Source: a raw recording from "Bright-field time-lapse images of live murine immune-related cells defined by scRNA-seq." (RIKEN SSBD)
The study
Single live mouse cells were filmed in bright field, then isolated by an automated cell picker and profiled by single-cell RNA sequencing, which gave each cell its type. One set covers three cell lines (T cell, leukemia, hematopoietic progenitor); the other covers primary peripheral blood mononuclear cells (CD4+ T, CD8+ T and B cells).

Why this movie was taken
It is one of many recordings linking a cell's appearance over time to its sequenced type, and was not chosen for any event. It shows one primary CD4+ T cell. Nikon Ti2-E inverted microscope, 20x objective, one focal plane, no fluorescent marker; grey level is optical contrast and depends on focus. 30 frames, 1 min apart, 0 to 29 min. The field is a 32 x 32 µm crop, enlarged 4x (bicubic) from 100 x 100 px to 0.08 µm per pixel, so real detail is limited to the original 0.32 µm pixels. Contrast is fixed; no frames were dropped or averaged. The crop appears re-centred on the cell in each frame (inferred), so travel across the dish cannot be read. No treatment or control is recorded; medium, temperature and substrate are unknown.

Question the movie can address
How do the cell's outline, size and internal bright-field texture compare from minute to minute, if they differ at all?

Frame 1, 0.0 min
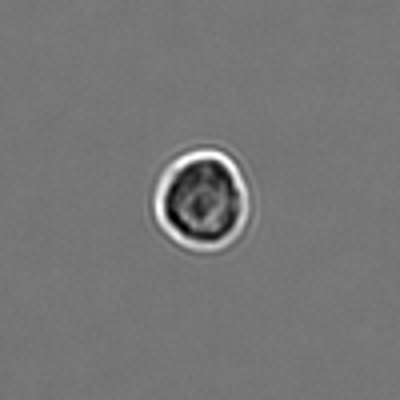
The cell is a primary mouse CD4+ T lymphocyte, identified by the sequencing done after filming, and it appears rounded and unpolarised. In resting T cells generally, a large nucleus packed with condensed chromatin fills most of the volume, leaving a thin rim of cytoplasm with few organelles. A contractile actin cortex beneath the membrane holds the cell round, anchored by ERM proteins that also support short microvilli. When chemokine, adhesion or antigen signals arrive, such cells can polarise within minutes, extending an actin-rich front and a myosin-rich uropod; activation into a larger blast takes many hours.

Here the cell body spans roughly 6 to 7 µm inside its refractive edge, the size of a small lymphocyte rather than a blast. Its outline is slightly ovoid, with a flattened flank and a faint notch on one side, so cortical tension is probably a little uneven, but no lamellipodium or uropod is resolved. The mottled interior probably mixes chromatin clumps with overlying cytoplasm and surface folds; with one focal plane and no label, the central dark spot cannot be called a nucleolus. The continuous, sharp boundary, without blebs, gives no sign of death. The following minutes test whether this shape and texture are stable or constantly remodelled.

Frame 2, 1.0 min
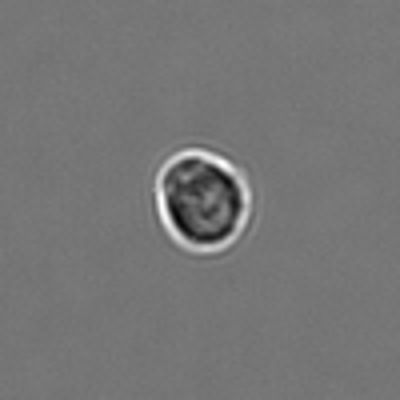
Within one minute the T cell has changed its outline without clearly changing its size, so the rounded shape is not static. It is now a tilted oval: one end bulges slightly, and the adjoining flank has straightened. The dark rim under the edge is weaker at the bulging end, where a paler patch has appeared, and the central dark spot has given way to a different mottled pattern.

The cell has also moved. Measured against the fixed grain of the background, it shifted by about 6 µm, nearly its own width. If it rolled without slipping, that would be about a quarter turn, enough to show a new face of an already uneven body and replace the whole texture. The other explanation is that the actomyosin cortex relaxed locally and cytoplasm flowed into that end, pushing the nucleus toward the other. In lymphocytes generally, cortical actin turns over fast enough for this.

Outline and texture changed together, which fits either reading. Faint irregularities just outside the edge may be small surface projections, but they are near the resolution limit. One interval cannot establish polarisation.

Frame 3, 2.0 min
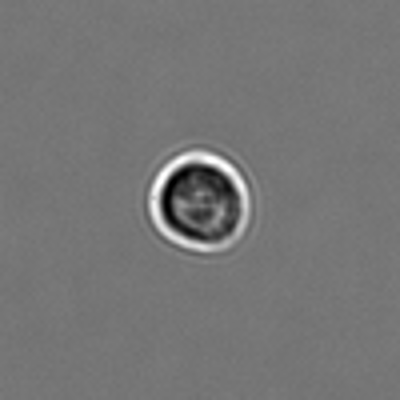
The T cell has rounded up again instead of building on the bulge, so the oval of a minute ago was a transient shape or viewing angle, not the start of a visible polarised front. The formerly bulging end now has a smooth curve and a thick dark rim. The weaker rim lies at roughly the opposite side, where the outline forms a blunt corner beside a flattened flank.

The cell shifted only about 2 µm in this minute. A roll over that distance would turn it by less than a tenth of a turn, too little to carry a soft end to the opposite side. Unless it spun in place, the cortex therefore more probably regained tension at the first site while yielding at another, with cytoplasm shifting around the stiffer nucleus. The internal mottling has nevertheless rearranged, so some turning remains possible.

The broader bright edge could mean that the cell has become more spherical and taller, but a small focus change would do the same, so it is not evidence of swelling. No bleb, lamellipodium or uropod is resolved.

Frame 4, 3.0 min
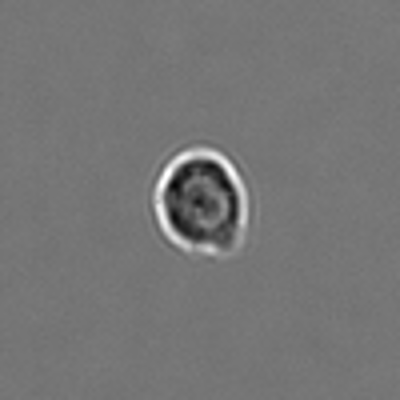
The T cell now has a small corner at the site where its rim was weak a minute ago. The body has narrowed and lengthened into a teardrop with little change in projected area, which suggests redistributed volume rather than swelling. The refractive edge fades over the corner, as expected if this part is thinner and flatter, and the flank beside it is indented.

Either actin polymerisation is driving the membrane outward, or the cortex has weakened and pressure is pushing cytoplasm through. The indentation could mark local contraction or a membrane fold. The earlier weak rim is poor evidence for either. The edge was faintest on this same side at 0 min as well, and round, undeformed cells in this dataset can show a steady one-sided fading, so part of it is probably optical.

The cell also moved nearly 7 µm in this minute, about a third of a turn if it rolled, so an existing point could have come into profile. The mottled, rounded central zone stays out of the corner and may be the nucleus, leaving mainly cytoplasm there. Whether this is a front, a uropod or a passing bulge depends on whether it persists.

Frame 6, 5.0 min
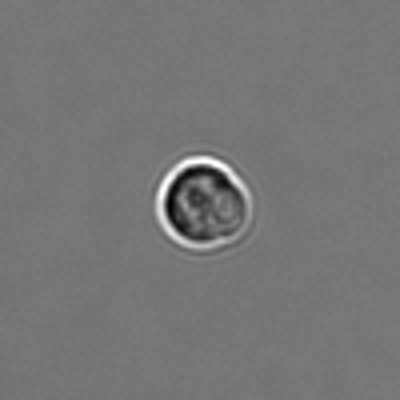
The T cell did not keep the corner it was pushing out. It drew back to an almost circular outline by 4 min, then bulged again by 5 min as a broader, blunter lobe on the neighbouring flank. The earlier corner was therefore not a lasting front or uropod, unless the cell, which moved 5 to 6 µm in each of these minutes, rolled and hid it from view.

The new lobe is set off by a shallow indentation on each side, and both its dark rim and its refractive edge are weak. A pale patch lay under this flank a minute earlier. One reading is that the cortex softens locally, cytoplasm flows in, and contraction at the lobe's margins shapes a shallow neck. Actin-driven protrusion would look similar here, and a quarter turn over such a distance could bring an existing lobe into profile. The lobe contains curved texture, so it is not a clear, organelle-free bleb, and part of the nucleus may reach into it. Projected size has not risen, which favours redistribution of volume over swelling.

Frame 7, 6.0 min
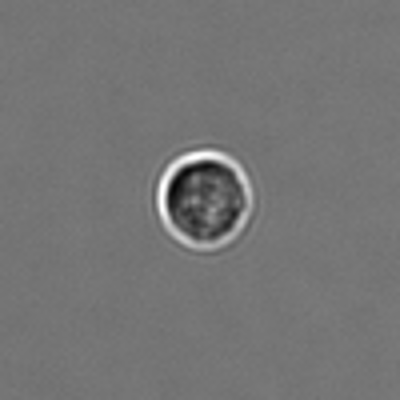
The T cell no longer shows the lobe after a minute, so this broader bulge was also short-lived or has turned out of profile. The outline is now close to a circle, both indentations have largely smoothed out, and a refractive edge again runs all the way round. A small pale spot and a slight angle remain on the flank where the lobe was, perhaps the last of it. Projected size is slightly larger, by about 4 to 8%, so no volume was visibly lost.

In blebbing cells generally, actin reassembles under the bulging membrane and myosin II pulls it in; retraction takes about half a minute in mouse cytotoxic T cells lacking Arp3 (PMC7028084) and 1 to 2 min in other cells (PMC4632591). That timing fits, but an actin-driven protrusion that collapsed would look the same. Rolling is a serious alternative here, because the cell moved about 8 µm in this minute, its largest step so far. The curved structure in the lobe has given way to fine mottling throughout, so it cannot be identified as nucleus; rearrangement, turning or a focus shift could each explain its loss.

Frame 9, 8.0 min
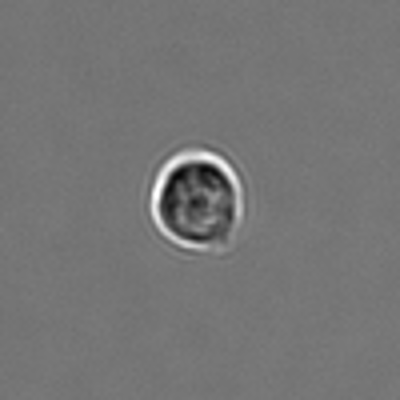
The T cell is deforming again just as its travel across the dish stops. It moved about 5 µm between 6 and 7 min but only about 1 µm by 8 min. At 7 min it was angular, with a bulging shoulder beside a straightened flank and a weak edge along the neighbouring side. By 8 min the shoulder has smoothed away, and a point about 1 µm across projects near one end of that weakly edged side, next to a slight indentation.

This resembles the 3 min corner in form and lies on the same side of the imaged cell: the refractive edge fades over the tip, suggesting a thin projection, while the rest of the body stays rounded and similar in size. That side has had the faintest edge in most frames so far, round ones included, so a weak edge before a corner says little about the cortex.

The lack of travel is more informative. A 1 µm roll would turn the cell only slightly, so this corner is more probably a real local deformation, by cortical yielding or by a small actin-driven protrusion. Repeated brief attempts without a lasting front suggest the cell is probing or fluctuating rather than stably polarised. A dark central spot has returned, but its inconsistency still prevents identification as a nucleolus.

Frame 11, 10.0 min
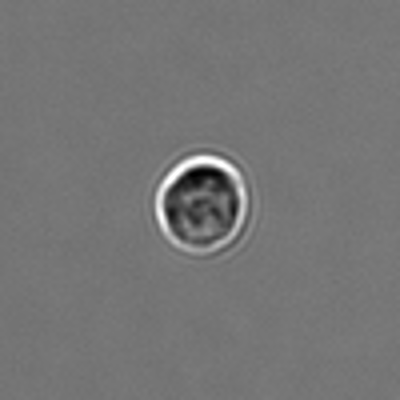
The T cell has withdrawn the small corner and restored a closed, slightly oval outline, apparently in two steps. The point was gone by 9 min, but that end still had a faint, uneven edge with a small bright spot and patchy texture beneath it. By 10 min a continuous edge runs around it, leaving only a slightly flattened flank.

The cell stayed in place while this happened, moving less than 1 µm in each minute, so rolling is an unlikely way to lose the corner. The membrane may have been pulled in first, with the cortex beneath it evening out afterwards; a thin projection folding back could look similar. The weak edge at 9 min led to smoothing rather than a new corner, so such an edge does not reliably predict protrusion.

Projected size is little changed, again favouring redistribution of volume. The central dark spot has broken into curved dark strands, which supports treating it as a shifting optical pattern rather than a fixed nuclear landmark.

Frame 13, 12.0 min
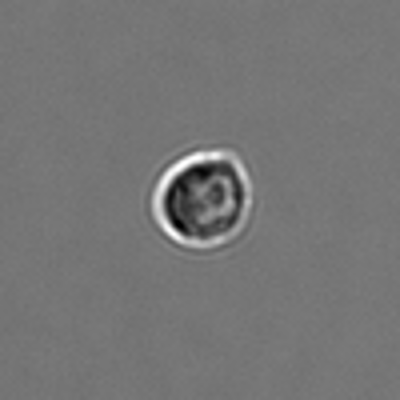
The T cell is deforming again while staying in place. It first yields along one flank, then forms a small corner at a different place. At 11 min that flank flattened, its edge and dark rim weakened, and a pale patch reached the margin. By 12 min the flank had rounded out and regained much of its rim, while a blunt corner with a faded edge had risen about a quarter of the way round the margin.

The corner did not form at the palest site, which further weakens the idea that a weak edge predicts where the cell will protrude. Tension may have recovered at the first site as cytoplasm shifted to another, or actin may have pushed out the corner independently. The cell moved only about 1 µm in each minute, and its internal pattern is better preserved than in the travelling minutes earlier. Both make a large turn unlikely, though a smaller roll remains possible.

A dark spot partly enclosed by a paler band appears at both 11 and 12 min, nearer the deforming side at 12 min. It may be one internal structure, but cannot be identified. Projected size changes little, and no lasting front has formed.

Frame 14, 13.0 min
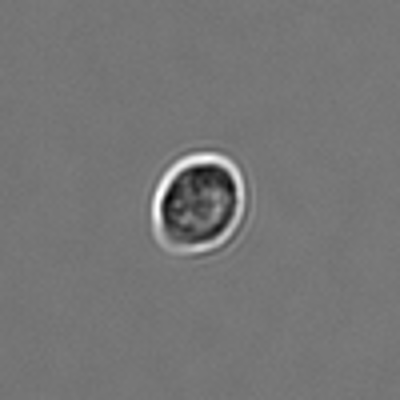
The T cell has withdrawn the 12 min corner and yielded at nearly the opposite end, so its deformation has switched poles within a minute. The former corner is now a smooth curve with a continuous refractive edge. The opposite end, which had the thickest dark rim, has become a blunt bulge with a faded edge and weak rim, making the body a tilted oval of similar projected size.

Contraction at the old corner may have raised pressure and pushed cytoplasm toward a newly softened cortex, or the two ends may have changed independently. A half-turn could also carry a soft end across, but the cell moved less than 1 µm, so it would have had to spin in place. The changed shape of the deformed end, from sharp to broad, also means that turning alone would not explain everything. Local deformation at both ends is the simpler reading.

The enclosed dark spot has given way to finer mottling, with only a diffuse dark patch beside a pale arc, so it cannot be followed as one structure.

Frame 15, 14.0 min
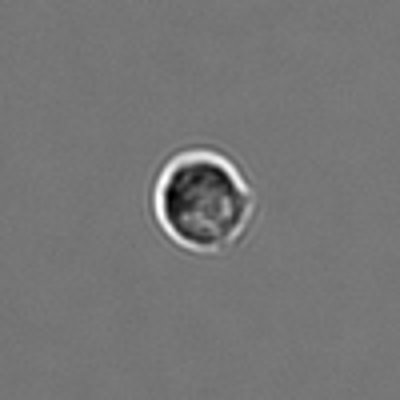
The T cell has rounded off the blunt end and is now deforming a flank well away from it, so the 13 min bulge was another brief shape. That end again has a smooth curve and a strong edge. On the new flank, the refractive edge breaks at a small pointed corner and again further round, and a straighter, fainter stretch of margin joins the two breaks. Projected size is about the same.

The cortex may have yielded along this whole stretch, letting cytoplasm form a shallow, thinner cap anchored at both ends. Alternatively, actin may be pushing out a low ruffle, or two small projections may flank a flattened surface.

The cell still stays in place, moving about 1 µm, and a grey patch beside a pale arc lies in a similar place at 13 and 14 min. Together these favour new local deformation over a rolled-in bulge. The surrounding mottling has still rearranged, so some turning on the spot remains possible.

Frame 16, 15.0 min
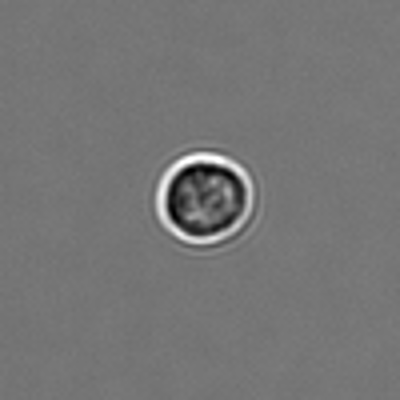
The T cell has drawn in the shallow cap and both breaks beside it within a minute, closing its outline into a smooth, slightly flattened oval. The dark rim is now thick almost all the way round, and the refractive edge is continuous, though still thinner along the flank that had yielded. The cortex has probably regained tension across that whole stretch, pulling the membrane in and returning cytoplasm to the body. A collapsed actin ruffle would look much the same.

The pale arc near this flank and a pale patch toward the opposite side keep roughly their 14 min positions, although the mottling between them has changed. If they are the same structures, the cell turned little, so local retraction explains this recovery better than rolling.

The projected outline is slightly smaller, mostly because one axis shortened. Rounding up into a taller shape could do this without losing volume, and a small focus shift could contribute.

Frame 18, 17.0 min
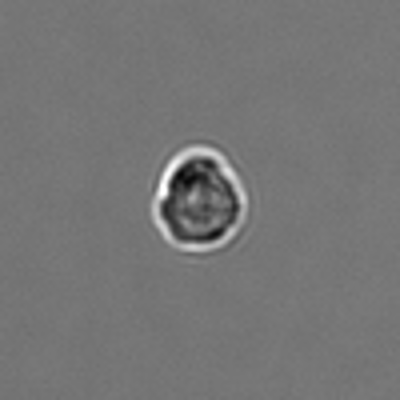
The T cell has gone from a smooth oval to a deformation of its whole body, rather than of one flank, and it has started to travel again. By 16 min, still in place, its outline was polygonal, with a small point and adjacent indentation on one flank and a flattened stretch elsewhere. By 17 min it has moved nearly 5 µm, its first real step after about nine minutes at rest. The point has blunted and the cell has become a pear, with a sharp notch on one shoulder and a shallower dent on the opposite one setting off the narrower end.

Paired indentations suggest that the cortex may be contracting around a partial waist and squeezing cytoplasm forward. Softening at the narrow end, or turning of an already uneven cell as it moves, could also contribute. The narrow end keeps a continuous refractive edge and contains dark, textured material, so it looks thick and filled, unlike a thin lamellipodium or a clear bleb. A rounded, paler zone lies in the broad part and may be the nucleus.

The outline is longer and its projected area about 8% larger than at 15 min, which flattening could explain without swelling. Whether this is true polarisation, and whether the shape drives the movement or only accompanies it, depends on persistence.

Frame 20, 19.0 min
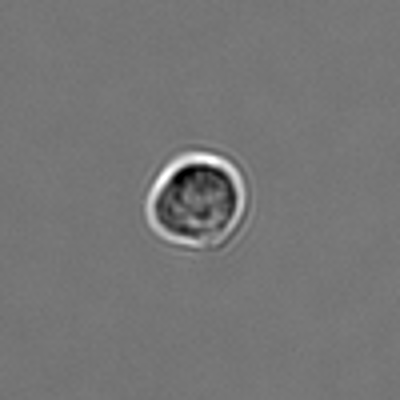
The T cell has abandoned the pear shape within a minute, so the apparent waist at 17 min was another passing contraction or surface fold rather than lasting polarisation. By 18 min both indentations are gone and the body is compact and nearly round, with a flattened flank meeting a blunt angle at the formerly broad end. By 19 min the cell has widened, filling out the side next to that flank, and a small corner with a broken refractive edge stands near the earlier angle.

The cell keeps moving, by about 4 and then 2 µm. Even so, a dark mass beneath the former narrow end and a pale arc toward the opposite end keep similar places throughout. If they are the same structures, the cell slid or crawled rather than rolled, and its cortex probably relaxed at the waist and then yielded locally at the other end; a small actin-driven protrusion there is equally possible. The outline shrinks by about 7% at 18 min, as rounding up would do without volume loss, and by 19 min it is wider and shorter but hardly larger.

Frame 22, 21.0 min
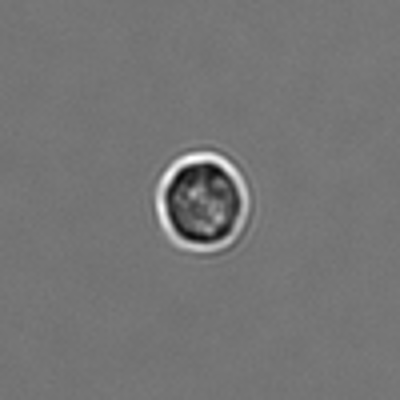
The T cell replaces its small corner with a paler, shallow cap on a neighbouring flank, then loses that too. By 20 min a continuous edge has closed over the corner, while the dark margin of the body sits back from a faint outer edge on the new flank. That leaves a pale, texture-poor strip roughly 1 µm deep, and the edge also breaks at a smaller site about a third of the way round.

The strip resembles a bleb more than the textured 5 min lobe did: membrane may have lifted from weakened cortex and filled with cytoplasm, while the denser body stayed behind. A thin actin-driven ruffle would look similar at this resolution, and normal mouse cytotoxic T cells did not bleb in one study, whereas cells short of Arp3 did (PMC7028084). By 21 min the outline is a smooth oval with a thick dark rim all round, so either cortical tension returned or the protrusion collapsed.

The cell moved about 5 and then 9 µm, and the pale spots inside have rearranged, so it probably turned. The cap lay to one side of the direction of travel, however, near the axis of such a roll, where turning would not easily hide it. Its loss is therefore more probably a real retraction. Projected size changes little, and no lasting front forms.

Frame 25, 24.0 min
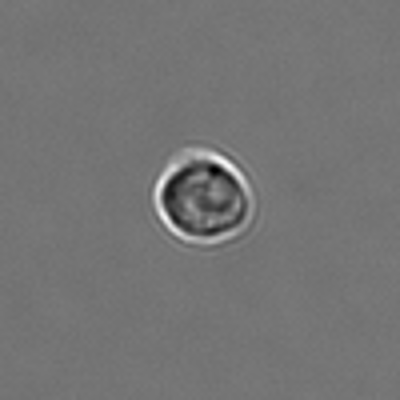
The T cell is changing shape at shifting sites while travelling fast, with a bleb-like cap now at the end opposite its most irregular margin a minute ago. By 22 min one end is pointed, with a shallow indentation on its flank. By 23 min that end has rounded, while the opposite end carries a pale cap and a textured lobe with a broken edge, separated by a groove. By 24 min that end is smooth, and a new pale cap lies near the 22 min indentation.

The caps resemble the 20 min strip: texture-poor, roughly 1 µm deep, with the body's dark margin set back beneath. Repeated membrane lifting from weakened cortex would explain this, and thin actin ruffles remain possible. Rolling is now an equally good explanation for the last change. The cell moved about 11, 5 and 11 µm in these minutes, and 11 µm is about half a turn for a cell this size. A half-roll along the direction of travel would carry the 23 min cap to roughly where the 24 min cap appears, so they may be one projection.

The lobe arose where the edge had weakened, but the first cap arose beside the thickest rim, so edge strength still predicts protrusion poorly. The groove could reflect local contraction or folding. The body's projected size changes little, and no lasting front forms.

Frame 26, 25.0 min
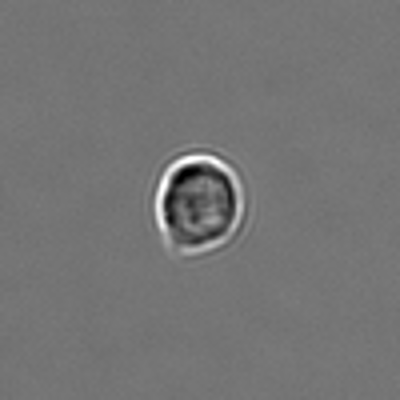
The T cell no longer shows its bleb-like cap after a minute, and a small, sharp corner now stands about a third of the way round the margin. At the former cap site the refractive edge is closed and strong, and the dark rim beneath it is now the thickest on the cell. This fits actin reassembling under the lifted membrane and myosin pulling it back, although the rim is optical contrast and does not measure cortical actin.

The new corner has a broken, fading edge and a weak dark rim, so it is probably thin. It arose where both looked strong a minute ago, so either the cortex yielded quickly or actin pushed out a small projection. A third reading is that no new projection formed. The cell moved about 9 µm, some two-fifths of a turn if it rolled along its path, which would bring the 24 min cap close to where this corner lies. The hooked dark texture inside has become separate spots, as turning would also produce.

The body is narrower and its projected area slightly smaller, which rounding up in height could explain without volume loss.

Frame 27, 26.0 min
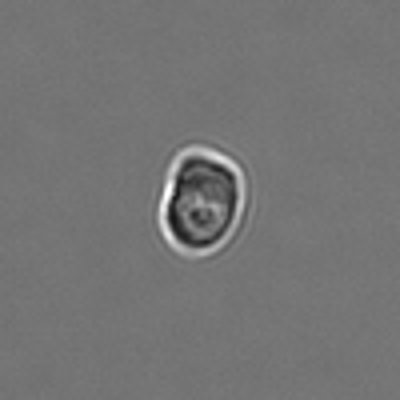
The T cell has lost its sharp corner and lengthened toward the opposite end, shifting from a small local projection to a whole-body deformation. The former corner is now a smooth curve with a closed edge and a thick dark rim. The opposite end, where the rim was thickest a minute ago, bulges out between a shallow dent on one flank and a flattened stretch that meets a blunt shoulder.

Contraction at the corner and the dent may have pushed cytoplasm into the bulging end as its cortex yielded, much as suggested at 17 min. That end is textured and keeps a continuous edge, so it looks thick and filled, unlike the pale caps. A pale arc inside it runs parallel to the margin and might mark the front of the denser body, a fold or the nuclear edge.

A dark cluster within a paler zone now lies toward the other end, but cannot be matched to the earlier spots. The cell moved about 5 µm, a quarter turn if it rolled, so the corner may have turned out of profile; rolling alone would not stretch the body into its most elongated shape yet. The cell is longer and slightly narrower, about 7.9 by 5.9 µm, which favours redistribution of volume over swelling.

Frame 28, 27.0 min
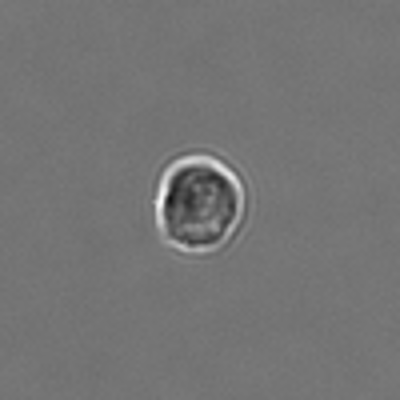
The T cell has drawn its elongated end back within a minute, so the 26 min stretch was another brief whole-body deformation, not lasting polarisation. Its long axis is about 0.8 µm shorter and its narrow axis about 0.4 µm wider. The flank dent has filled out, but the flattened stretch and blunt shoulder at the formerly bulging end remain, so recovery is incomplete.

The cortex probably relaxed at the dent while tension pulled the bulge in, returning cytoplasm to the body. The opposite end, which had a thick dark rim, now has a weaker one, with a pale band inside and a faded, slightly notched edge on one side, suggesting local yielding or a thin fold there. A tiny point near the former dent could be a microvillus bundle or membrane tag, but is at the resolution limit.

The dark cluster has given way to fine mottling and the cell moved about 4 µm, so some rolling remains possible. The slightly smaller projected area fits rounding up in height and does not require volume loss.

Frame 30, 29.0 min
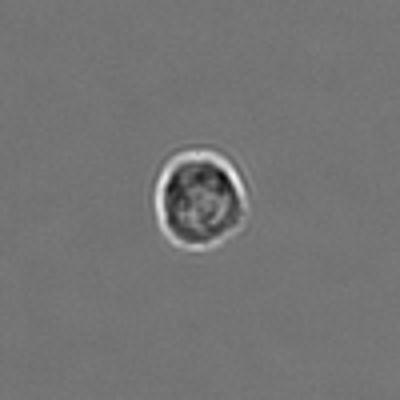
The T cell smooths its old shoulder and yields near the opposite end, where a bulge then seems to switch sides of a small indentation. By 28 min the flattened stretch and tiny point are gone, and a textured lobe with a faded edge sits beside a notch. By 29 min that lobe is rounded off behind a closed edge, and a blunt, weakly edged corner stands on the other side of a shallower dent in nearly the same place.

The dent could be a contracted band or fold, with the cortex regaining tension on one side and softening on the other. An actin-driven protrusion could also form the corner. The cell moved about 7 and then 5 µm, and a pale arc near this flank persists but shifts toward the corner, so some turning may contribute; simple in-plane rotation would not swap the bulge across the dent.

Projected size is similar. Over 29 min this small lymphocyte changes outline almost every minute, with no lasting front, uropod or sustained growth visible. It also ends about 110 µm from where it began, after a nearly straight path broken by a rest from about 7 to 16 min. Its shape changed during that rest too, which fits a living, active cortex without stable polarisation. Such straight travel by a rounded cell may be passive drift or rolling rather than crawling; the cause is unknown.

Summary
A small CD4+ T lymphocyte probably keeps its shape through a balance between contractile actomyosin cortex, internal pressure and a large, stiff nucleus. Here that balance fluctuated almost every minute around a rounded body about 6 to 7 µm across. The cell showed small corners (3, 8, 12 and 25 min), a textured lobe (5 min) and pale, bleb-like caps (20, 23 and 24 min), most of them gone within about a minute. Whole-body deformation, to a pear at 17 min and an elongated form at 26 min, was equally brief. Between these episodes the outline closed into a near-circle or smooth oval (6, 15 and 21 min), and it ended with a blunt corner at 29 min.

The cell also travelled. Measured against the fixed grain of the background, it moved about 2 to 8 µm per minute until 7 min, rested until 16 min, then moved about 2 to 11 µm per minute, ending about 110 µm away. Its outline kept changing during the rest (8, 12, 13 and 14 min), so rolling across the dish cannot explain those shapes. Local cortical yielding with actomyosin recovery, or actin-driven protrusion, probably does. In the travelling minutes rolling remains a real alternative, above all for the caps and corner from 23 to 25 min. No lasting front, uropod, sustained growth or sign of death appeared.

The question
The movie answers this partly. It answers clearly for outline: the cell is rounded at 6 and 21 min, but cornered or notched at 14 and 29 min, and successive frames such as 16 to 19 min show reversal within a minute. Size is answered only as projected area, which stays within about 6% of its mean, lowest at 15 and 20 min and highest at 3 min, with no significant trend; height and volume were not measured. Internal texture changes in nearly every frame while the cell travels and tends to be better kept from minute to minute while it rests, as at 9 to 12 min. That suggests turning contributes to the texture changes, though the link is only moderate. The refractive edge and interior also lose some contrast in the last ten minutes, through focus drift or a flatter cell.

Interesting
1. The cell may make two kinds of protrusion: texture-poor caps (20, 23, 24 min) and filled lobes (5, 28 min). These could be blebs and cytoplasm- or nucleus-filled bulges. Confidence is low: in mouse cytotoxic T cells, blebs grew in about 19 s and retracted in about 32 s, and appeared only after Arp3 was reduced (PMC7028084), so frames a minute apart cannot follow one. The 23 to 25 min cap and corner could also be one projection rolled around. Membrane, F-actin and DNA labels imaged every few seconds, with and without myosin II or Arp2/3 inhibition, would distinguish these.

2. The refractive edge is faintest on the same side of the imaged cell in most frames, yet outline protrusions show no significant preferred direction. Round cells in the same dataset also show one-sided fading, so this is probably optical and should not be read as a weak cortex or hidden polarity. Confidence is moderate. Imaging a round bead in the same place, or through focus, would test it.

3. The cell travels nearly straight, and pauses for nine minutes, without lasting polarity. Another CD4+ T cell of this dataset was drawn out into a long, narrow-tailed shape while it moved and rounded while it rested. This cell may therefore be carried or rolled by slow drift and held for a time by a weak contact; the other filmed cells checked also shifted in broadly the same direction. Confidence is moderate that it moved, low for the cause. Tracking inert beads beside the cell, with and without ICAM-1 or chemokine, would separate drift from crawling and show whether protrusions become stabilised.

